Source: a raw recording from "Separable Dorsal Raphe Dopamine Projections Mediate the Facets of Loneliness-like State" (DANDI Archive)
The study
The authors image central amygdala neurons in freely moving DAT-Cre mice to ask how dorsal raphe dopamine input and social isolation affect the way these neurons represent social and non-social stimuli. Dopamine neurons express the red-light-gated channel ChrimsonR, or tdTomato as a control.

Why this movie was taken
It is one of many sessions (group-housed with or without red light, or after 24 h of isolation) in a three-chamber arena: 5 min exploring, then 10 min with an unfamiliar juvenile mouse under one cup and a new object under another. This is a group-housed ChrimsonR male (C409, intermediate rank) in the red-light session. Neurons express GCaMP7f (brighter when active), imaged by one-photon miniature microscope through a GRIN lens. Left: spatially filtered fluorescence. Right: same field, each pixel minus its 25th percentile in the clip. An outer ring, if seen, is the lens rim, which can flicker with motion; dark halos round active cells come from the filter. The excerpt lasts 59.7 s (200 frames, about 0.3 s apart, six raw frames averaged each), starting 8.7 min into a 16 min recording, by protocol with juvenile and object present. Approach and light-pulse times are not given; scale is not recorded. The authors had already motion-corrected it. It was not chosen for its content and may be uneventful.

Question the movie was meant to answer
Does fluorescence in the central amygdala field change during this part of the session, and if so where and when?

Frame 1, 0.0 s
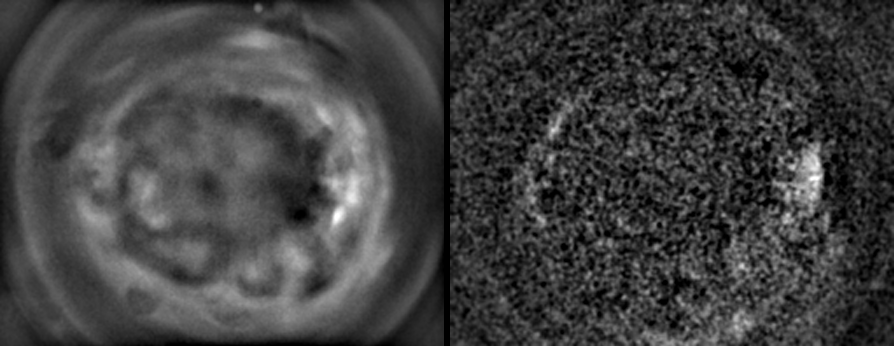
The field holds central amygdala neurons, mostly GABAergic cells that inhibit one another and project to brainstem, hypothalamic and extended-amygdala targets to shape defensive, appetitive and social behaviour. Dorsal raphe dopamine axons innervate this nucleus. In other work these raphe cells have been linked to arousal and the response to isolation, and many can co-release glutamate. Here red light can drive them through ChrimsonR, so the session probes whether their input alters how amygdala neurons respond to a juvenile or an object. When a neuron fires, calcium enters and GCaMP7f brightens within a fraction of a second, then fades as calcium is cleared.

At the start, most of the population sits near its own low baseline: the baseline-subtracted view is largely noise, although rounded, probably somatic profiles line the edge of the dim central tissue in the filtered view. The exception is a broad patch of tissue at one lateral margin, where GCaMP7f is above baseline. It is larger than the individual rounded profiles, so it probably reflects several neurons or blurred neuropil rather than one cell. A thin raised crescent on the opposite margin makes slight tissue movement against the lens rim a real alternative. Later decay would favour calcium; no behaviour or light pulse can be assigned.

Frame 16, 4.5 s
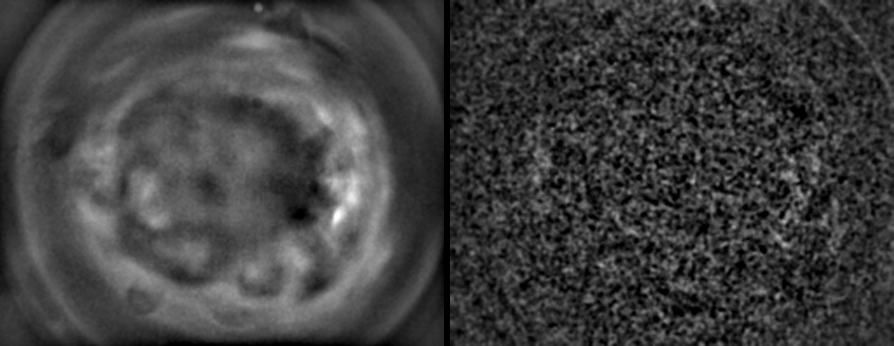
The amygdala population settles toward baseline: the raised patch at the lateral margin loses most of its signal within about 2 s, and by 4.5 s only faint traces remain. That pace could fit neurons that have stopped firing and are pumping out and buffering calcium as GCaMP7f releases it. The decay I said would favour calcium is only partial support, however. The patch narrows to a thin crescent hugging the rim before it fades, and a separate arc along the adjoining rim is already bright by 0.9 s and lingers to about 3 s, so tissue shifting or refocusing under the lens probably contributes.

A better candidate for neuronal firing is a compact, roughly cell-sized spot among the rounded profiles at the lower margin. It rises by 3.0 s, is clear at 3.6 s and has fallen to about a quarter of that by 4.2 s, staying at most faint at 4.5 s, while the nearby arc fades rather than rises. It could be a brief, weak transient in one or a few cells. Nothing resembles a population-wide response, such as synchronous dopamine input might produce.

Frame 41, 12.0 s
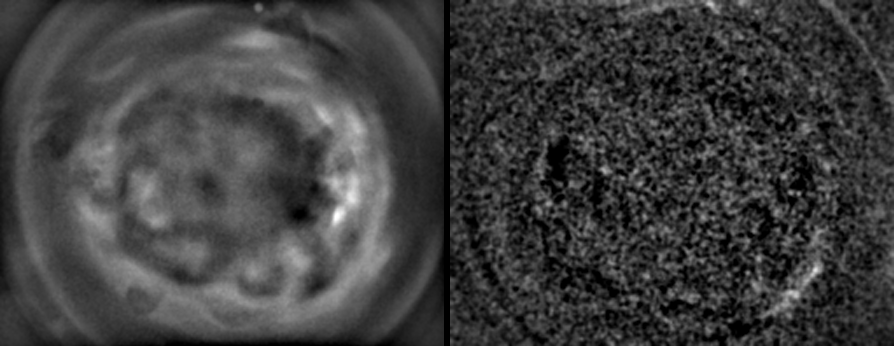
One or a few neurons at the lower margin of the field probably become active for several seconds, while most of the amygdala population stays near baseline. The compact, cell-sized GCaMP7f spot is already raised at about 5 s, builds to a peak at 7.5 s and has lost about half of it by 8.4 s. It then lingers at roughly half the peak until about 11 s and is close to baseline by 12.0 s. It lies where the earlier brief transient was, so a repeatedly active cell is plausible. The build-up over two to three seconds would fit repeated spiking. A near-complete loss at 9.0 s, recovered by 9.3 s, is too short to mark a pause between two bursts with confidence, and the rim and tissue edges shift soon afterwards; a smaller neighbouring spot near 9.6 s is similarly doubtful.

The longer arcs are probably not firing. One margin stays bright from about 5 to 10 s, then drops below its baseline as the opposite margin brightens, from about 10.5 s to 12.0 s. This opposed change along edges fits a change in tissue position or focus, perhaps as the mouse moves. Sparse activity gives no sign of synchronous recruitment by dopamine input.

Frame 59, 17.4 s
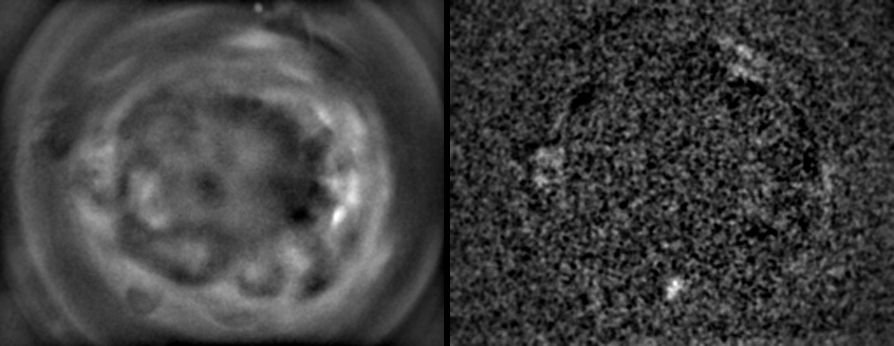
A neuron, or a tight cluster, at the lower margin probably becomes active again, about as strongly as at 7.5 s, while the rest of the amygdala population stays near baseline. Its GCaMP7f signal is modest from 12.9 to 14.4 s, rises abruptly to compact and bright by 14.7 s, holds until 15.6 s, falls to about half by 16.5 s and climbs again by 17.4 s. The signal never returns to baseline between these rises, so they may be one fluctuating period of activity rather than separate bursts. The partial fall within a second could reflect slowing spikes, but a brief focus change could also have dimmed the site.

The spot holds its place while the marginal arcs change on their own schedule, which strengthens the case for a repeatedly active local source. Those arcs move between margins, often with dark edges beside them, so changes in tissue position or focus remain likelier. A faint lateral patch at 17.4 s is ambiguous for the same reason. Such isolated activity could reflect local or sensory input; nothing here ties it to the juvenile, the object or dopamine release.

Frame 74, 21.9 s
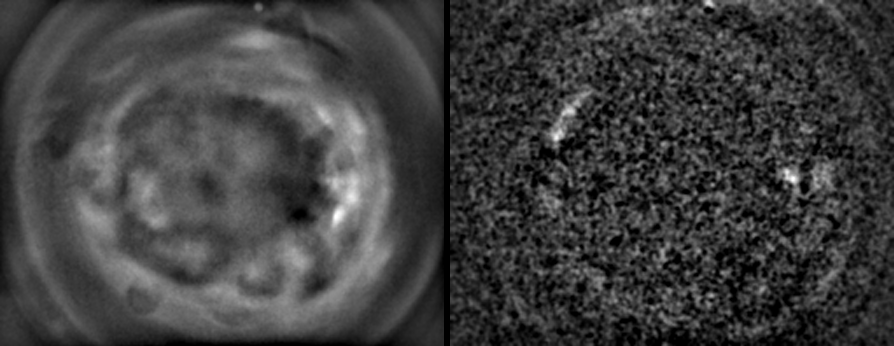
Two local sites become active together for about two seconds, at the lower margin and beside the brightest lateral tissue, with no comparable change in the central amygdala tissue. The lower-margin GCaMP7f signal climbs steadily from 17.4 s to a peak at 19.8 s, its highest so far though only about 15% above the 7.5 s peak. It falls to less than half by 20.4 s, recovers to about two thirds at 20.7 to 21.3 s and is nearly gone at 21.9 s. A build-up over about two seconds would fit repeated spiking that adds calcium faster than the cell clears it. The dip and return could be another burst, but the signal turns hook-shaped then, so a small focus change, or a neighbouring cell contributing, is also possible.

The lateral site rises from baseline at 17.4 s to near its maximum by 18.3 to 18.6 s, holds to about 19.5 s and falls to half by 20.1 s. A rise within a second followed by a slower fall is the expected shape of a calcium transient, and the slight sideways shift of the surrounding tissue is too small to produce it, so firing in one or a few neurons is plausible. A weaker compact spot returns there by 21.9 s. An adjacent dark patch and changing arcs still leave a focus change possible.

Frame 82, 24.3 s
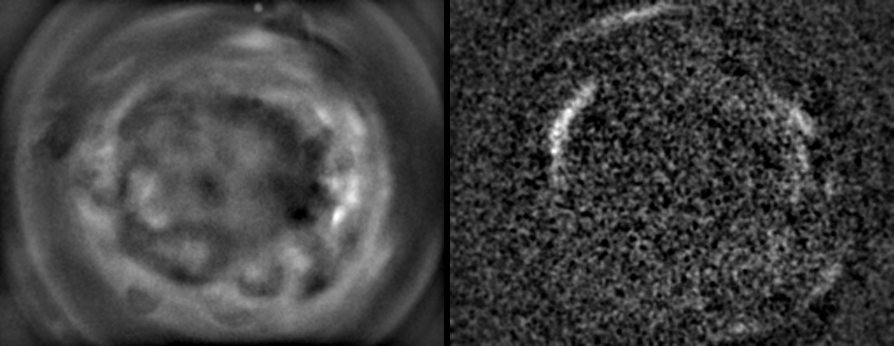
The amygdala population stays mostly quiet, and the lower-margin neuron or cluster does not resume its strong bouts. A faint patch near that margin at 22.2 s is gone by 22.8 s, too brief and weak to count as firing with confidence.

The second candidate neuron, at the lateral margin, now looks less convincing. Its compact signal fades at 22.2 s and returns at 22.8 s, but by then it joins a thin streak along the tissue edge as a bright arc appears just above it. It is lost by 23.1 s, with only a faint trace at 24.0 s. A small calcium transient is still possible, but an edge shifting under the lens explains the streak better.

Arcs on both sides of the tissue, and others farther out near the lens rim, persist from 22.8 s to the end, with the lateral one weakening. Such curved changes, reaching beyond the cellular region, probably reflect a maintained shift in tissue position or focus rather than dopamine-driven recruitment.

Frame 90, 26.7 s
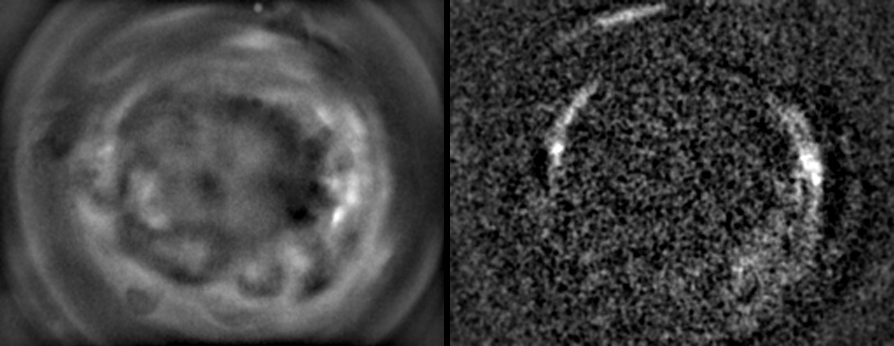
The amygdala tissue probably shifts again under the lens, and at most a weak, diffuse neuronal signal accompanies it. From 25.5 s GCaMP7f fluorescence rises in a broad band along the lateral and lower-lateral margin, where rounded profiles lie. By 25.8 s parts of the opposite margin also brighten, forming a partial ring. The band splits into parallel strands at 26.4 s, then by 26.7 s the lateral part condenses into a bright arc with a dark outer edge. Calcium entering fixed cells would not readily remodel the signal this way, whereas displacement or defocus would.

The softer patch at the lower-lateral margin is harder to dismiss: it persists to 26.7 s, away from the sharpest edge, so low-level firing in several neurons or their neuropil could contribute. A compact lower-margin spot, faint at 25.5 s and clearer at 25.8 s, is lost by 26.4 s; it could be a brief transient, but the ring-like change makes it doubtful. The central tissue stays near baseline, so nothing indicates population-wide recruitment.

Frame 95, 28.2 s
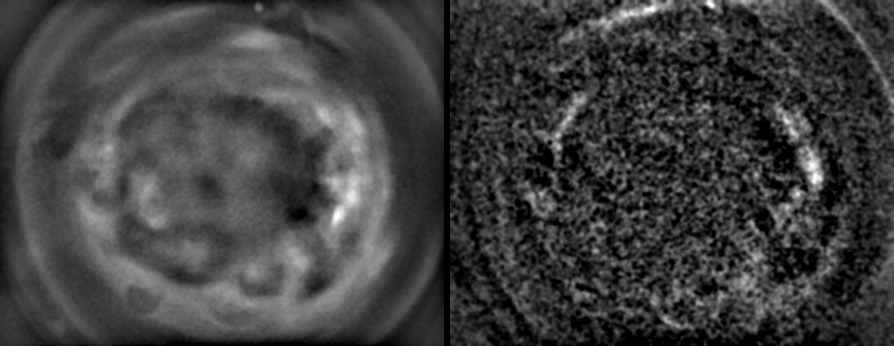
The amygdala population stays near baseline, and tissue still moving or defocusing under the lens probably accounts for most of the change. GCaMP7f fluorescence along the lateral margin stays high to 27.6 s, then weakens, while the arc on the opposite margin fades gradually. From 27.3 s a thin line also appears far outside the cellular region, along the lens rim, and it strengthens to 28.2 s. Neuronal calcium cannot brighten the rim, so the shift appears to be evolving rather than recovering.

The inner side of the lateral arc separates as a strand at 27.3 s, shrinks to a compact spot by 27.9 s and is faint at 28.2 s. A brief transient in one neuron beside the brightest tissue is possible, but its origin in a splitting edge makes that weak. The lower-lateral patch persists but becomes mottled, with a dark area opening within it by 28.2 s, which weakens my earlier suggestion of low-level firing there. The lower-margin neuron or cluster shows no clear new bout.

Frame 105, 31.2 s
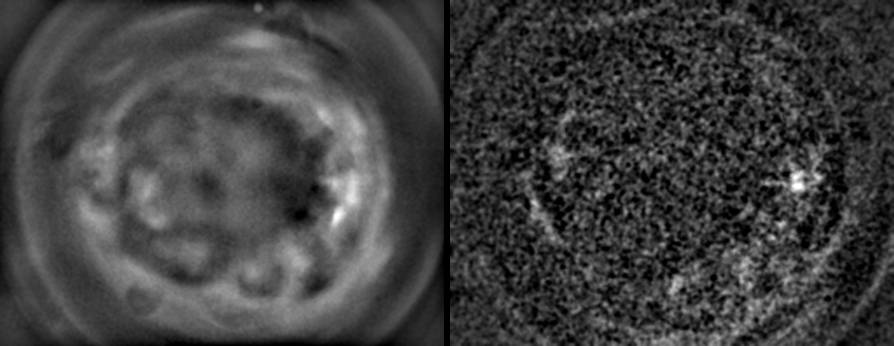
The amygdala tissue seems to settle back toward its usual position or focus under the lens, and one new candidate for neuronal activity emerges beside the brightest lateral tissue. The line along the lens rim stays up until about 30.6 s and is almost gone by 31.2 s, while the lateral arc splits at 29.1 s and shrinks to two compact spots by 29.7 s. These dim by 30.6 s as a short streak on the opposite margin, present from 29.7 s, persists and then stretches into an arc. Paired changes on both edges still fit displacement or defocus better than firing.

By 31.2 s a compact GCaMP7f spot stands out slightly inward of the fading pair. A calcium transient in one or a few neurons is possible, but its thin sideways arms follow the streaked texture of the tissue there, and fainter arcs remain along the lower-lateral and opposite edges, so a residual shift could also produce it. The lower-margin site sits at or just below its reference from 28.5 to 30.3 s, then rises weakly by 31.2 s, about as much as in the first brief event at 3.6 s. A faint lower-lateral haze returns, too diffuse to assign to cells. Central tissue stays at baseline.

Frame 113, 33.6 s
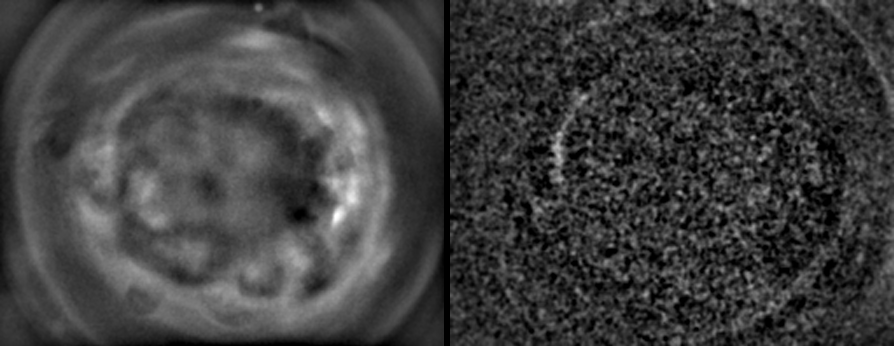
The amygdala population returns to near baseline, and the candidate neuron beside the brightest lateral tissue does not sustain its activity. Its compact GCaMP7f spot breaks into several short streaks by 31.5 s, as arcs appear around much of the lens rim, and it is essentially lost by 32.1 s. A cell clearing calcium should dim in place rather than fragment, so tissue movement or refocusing probably shaped much of this signal. A softer patch returns nearby at 32.4 to 32.7 s and is gone by 33.3 s; weak firing remains possible.

On the opposite margin, a spot at 31.5 s gives way to a thin arc that holds its place and fades slowly to 33.6 s, which fits a maintained tissue offset better than bursting. The lower-margin site falls back to its reference at 31.8 s and shows one brief flicker at 32.7 s, mostly lost by 33.0 s; that is too short to count as a bout. The lower-lateral haze fades. Nothing indicates population-wide recruitment.

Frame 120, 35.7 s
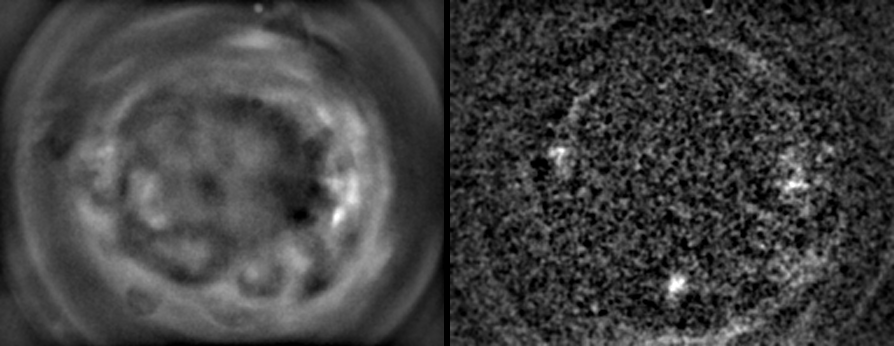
The neuron or tight cluster at the lower margin starts a new sustained bout, its first convincing one since about 21 s, while most of the amygdala population stays near baseline. Its GCaMP7f signal is absent at 33.6 s, faint at 33.9 and 34.2 s, bright by 34.8 s and still strong at 35.7 s. The spot keeps its place as the arcs around the tissue change, so calcium entry during repeated spiking, outpacing clearance, explains it better than displacement. Return to activity after about 12 s of near quiet suggests intermittent drive, whose source is unknown.

Neurons beside the brightest lateral tissue may also be active: a diffuse patch at 33.9 s nearly vanishes, then returns as a compact spot at 34.8 s, two spots at 35.1 s, a vertical smear at 35.4 s and a spot again at 35.7 s. Recurrence favours some firing, but the reshaping implicates movement. On the opposite margin, the fading arc gives way to a spot with a dark neighbour, more likely a shifting edge. Two or three local sites do not amount to population-wide recruitment.

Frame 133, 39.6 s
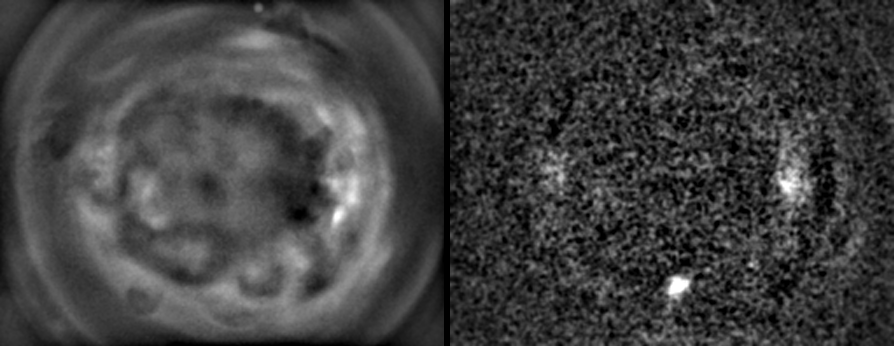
The neuron or tight cluster at the lower margin probably stays active in its longest and strongest period so far, while the central amygdala tissue stays near baseline. Its GCaMP7f signal is strong in every frame from 34.8 s and climbs to a maximum at about 39.3 s, some 15 to 20% above the 19.8 s peak. If this is calcium, sustained spiking would explain the slow climb and the lack of any return to baseline. The spot holds its place as the marginal arcs change, although small changes in its outline could reflect slight motion or a neighbouring cell.

Beside the brightest lateral tissue, the signal weakens at 36.3 s, stays patchy, then more than doubles between 38.7 and 39.6 s into a bright core where the compact site lit up near 18.6 s. That quick rise exceeds what the slight sideways shift of the tissue could produce, so neuronal firing is plausible, but a parallel dark strip just outside it leaves a focus change possible. Both sites therefore peak within about a second of each other, as they did near 19 s. The opposite-margin spot softens into a faint patch. Activity remains local, without population-wide recruitment.

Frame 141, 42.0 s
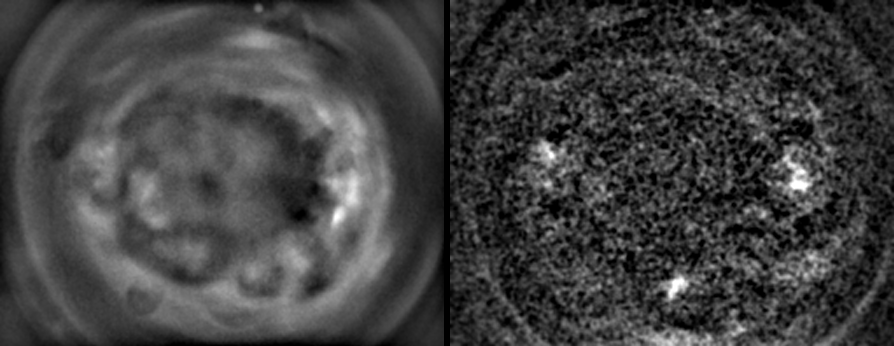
The lower-margin neuron or tight cluster probably remains active, but its signal begins to wane. Its GCaMP7f spot stays at its maximum until about 40.2 s, drops by a third at 40.5 to 40.8 s, partly recovers at 41.1 s and settles near two thirds of the maximum by 41.7 to 42.0 s. That uneven decline would fit spiking that slows and briefly recovers, although slight motion could alter the outline.

On the opposite margin a broad patch brightens between 39.3 and 40.2 s, fades by about 41.4 s and rises again by 42.0 s. Beside the brightest lateral tissue the earlier core loses nearly half its signal between 39.6 and 42.0 s, the slow fall expected as neurons clear calcium, while a sharper core grows just outside it by 42.0 s. Three separate margin sites are thus raised together near 40 s. Neurons sharing an input could do this, but arcs beyond the cells brighten near 40 to 41 s, and a lower-lateral band and the lens rim brighten by 42.0 s, so a common change in focus is also possible. Central tissue shows no clear recruitment.

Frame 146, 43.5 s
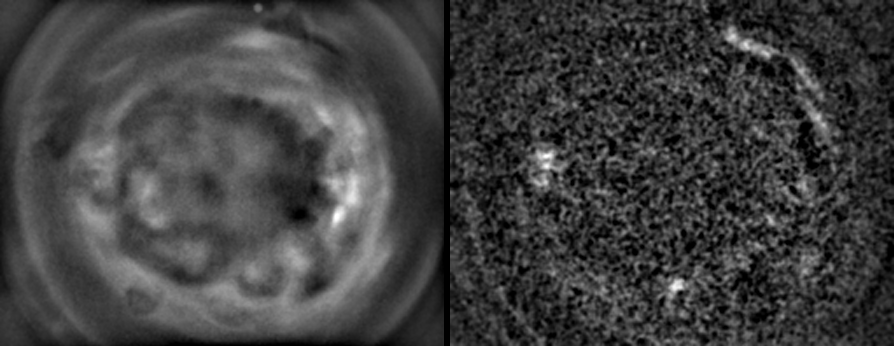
The lower-margin neuron or tight cluster probably stays active at about two thirds of its maximum until 42.9 s, then weakens. Its GCaMP7f spot stays compact and bright to then, dims at 43.2 s and is small but present at 43.5 s, at a little under half of the maximum and nearly 9 s after it became bright. If this is calcium, clearance now outpaces entry as spiking slows.

Neurons beside the brightest lateral tissue lose most of their remaining signal between 42.0 and 43.5 s. With the decline that began after 39.6 s, this makes a quick rise and a fall over several seconds, which resembles calcium clearance, though the lower rim line and lower-lateral band also fade, so a position or focus change may contribute.

On the opposite margin, a patch peaks at 42.3 to 42.6 s and then fades slowly, tightening by 43.5 s. It holds its place while other edges change, making local firing likelier than I first judged, though a lasting tissue offset remains possible. The streak outside the cellular region from 42.3 s, extending into a dark-flanked arc by 43.5 s, is probably displacement or defocus. Central tissue shows no recruitment.

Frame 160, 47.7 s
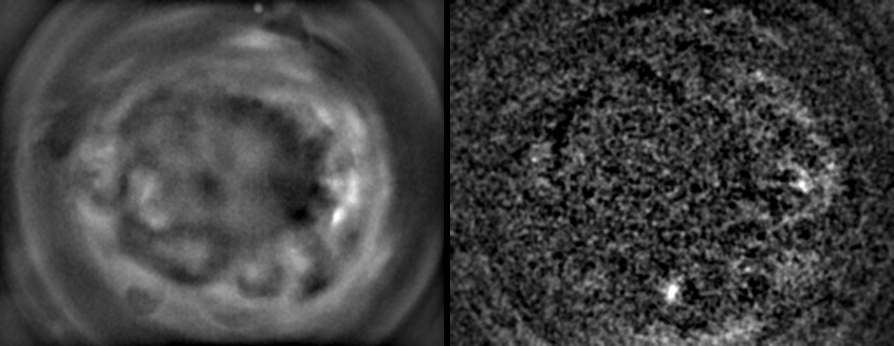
The lower-margin neuron or tight cluster probably remains active at a reduced, slowly declining level. After the weak point at 43.5 s its GCaMP7f spot recovers by 43.8 s to about 60% of its maximum, grows more elongated by 45.0 s, drifts down to about half by 47.4 s and is distinctly weaker, and confined to its lower part, at 47.7 s. The signal has now been up for about 13 s, which, if it is calcium, implies continued entry from repeated spiking. The changing outline could reflect slight motion or a neighbouring cell joining.

A new elongated patch appears in the upper part of the brightest lateral tissue at 45.0 s, peaks near 45.6 s and is nearly gone by 47.1 s. That course fits a short burst and calcium clearance, and its dark neighbour could be a filter halo. However, it lies along a tissue edge, while a dark edge develops on the opposite margin and a band brightens beyond the cells, so displacement or defocus probably contributes. The opposite-margin patch fades smoothly from its 42.6 s peak to baseline by about 47.4 s, halving in roughly two seconds. A quick rise and slow fall would suit neurons clearing calcium, although the dark edge beside it keeps a tissue shift possible. Central tissue shows no recruitment.

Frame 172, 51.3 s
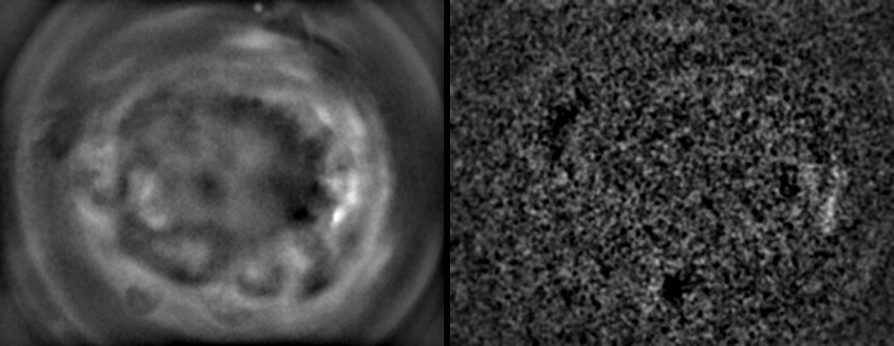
The lower-margin site abruptly loses its signal and drops far below any earlier level, which makes simple neuronal firing a less secure account of it. Its GCaMP7f spot is still at about half its maximum at 47.4 s, weaker at 47.7 s and below its lower-quartile reference by 48.0 s. It is darkest at 49.2 s, then recovers about 70% of the way to that reference by 51.3 s. Spiking that stops, perhaps under local inhibition, could let calcium fall, and a tonically firing cell could drop below its usual level. But the site loses over 40% of its whole range in 0.6 s, whereas clear transients in other recordings from this dataset rise quickly and usually take 1.5 s or more to halve.

The tissue around the site barely moves as this happens, so sideways displacement does not explain it, and the dark edge on the opposite margin was there before the drop. The upper part of the spot fades a moment before its lower tail, and a thin dark line then crosses the place, so a local focus change, or blood in a small vessel, is possible; neither can be confirmed here.

Beside the brightest lateral tissue, a compact spot is lost by 48.3 s, and a diffuse patch returns at 49.5 s. Weak firing is possible, but the thin streak along its outer edge from 50.1 s, with a dark neighbour inward, fits displacement better. Central tissue shows no recruitment.

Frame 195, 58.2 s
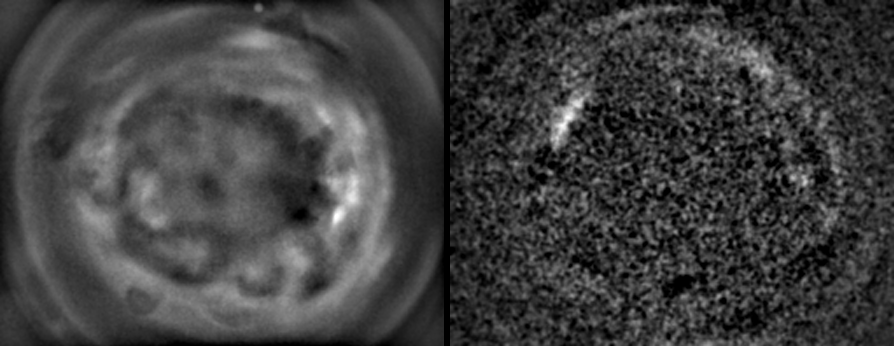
The lower-margin site recovers from its deep loss in two steps, and nothing shows sustained firing there. Its GCaMP7f signal climbs back close to its lower-quartile reference by 53.4 s, sinks again to a second, shallower minimum at about 54.6 s, and returns to the reference by 56.7 to 57.0 s. It rises above it only briefly, at 57.3 s, and is slightly below it at 58.2 s. A cell silenced and then resuming low tonic firing could recover over seconds like this. The second dip, however, coincides with an upper arc brightening and with the opposite margin's dark edge giving way to a faint bright spot, so a focus change probably has a part in it. The single rise at 57.3 s could be slight firing or motion.

Neurons beside the brightest lateral tissue may fire briefly: a compact, elongated spot is clear at 57.0 to 57.3 s and mostly gone by 58.2 s, although nearby streaks leave displacement possible. The upper arc that peaks near 54.6 s, and the strong opposite-margin streak and broad partial ring at 58.2 s, follow tissue edges and probably reflect renewed movement or defocus. Central tissue shows no recruitment.

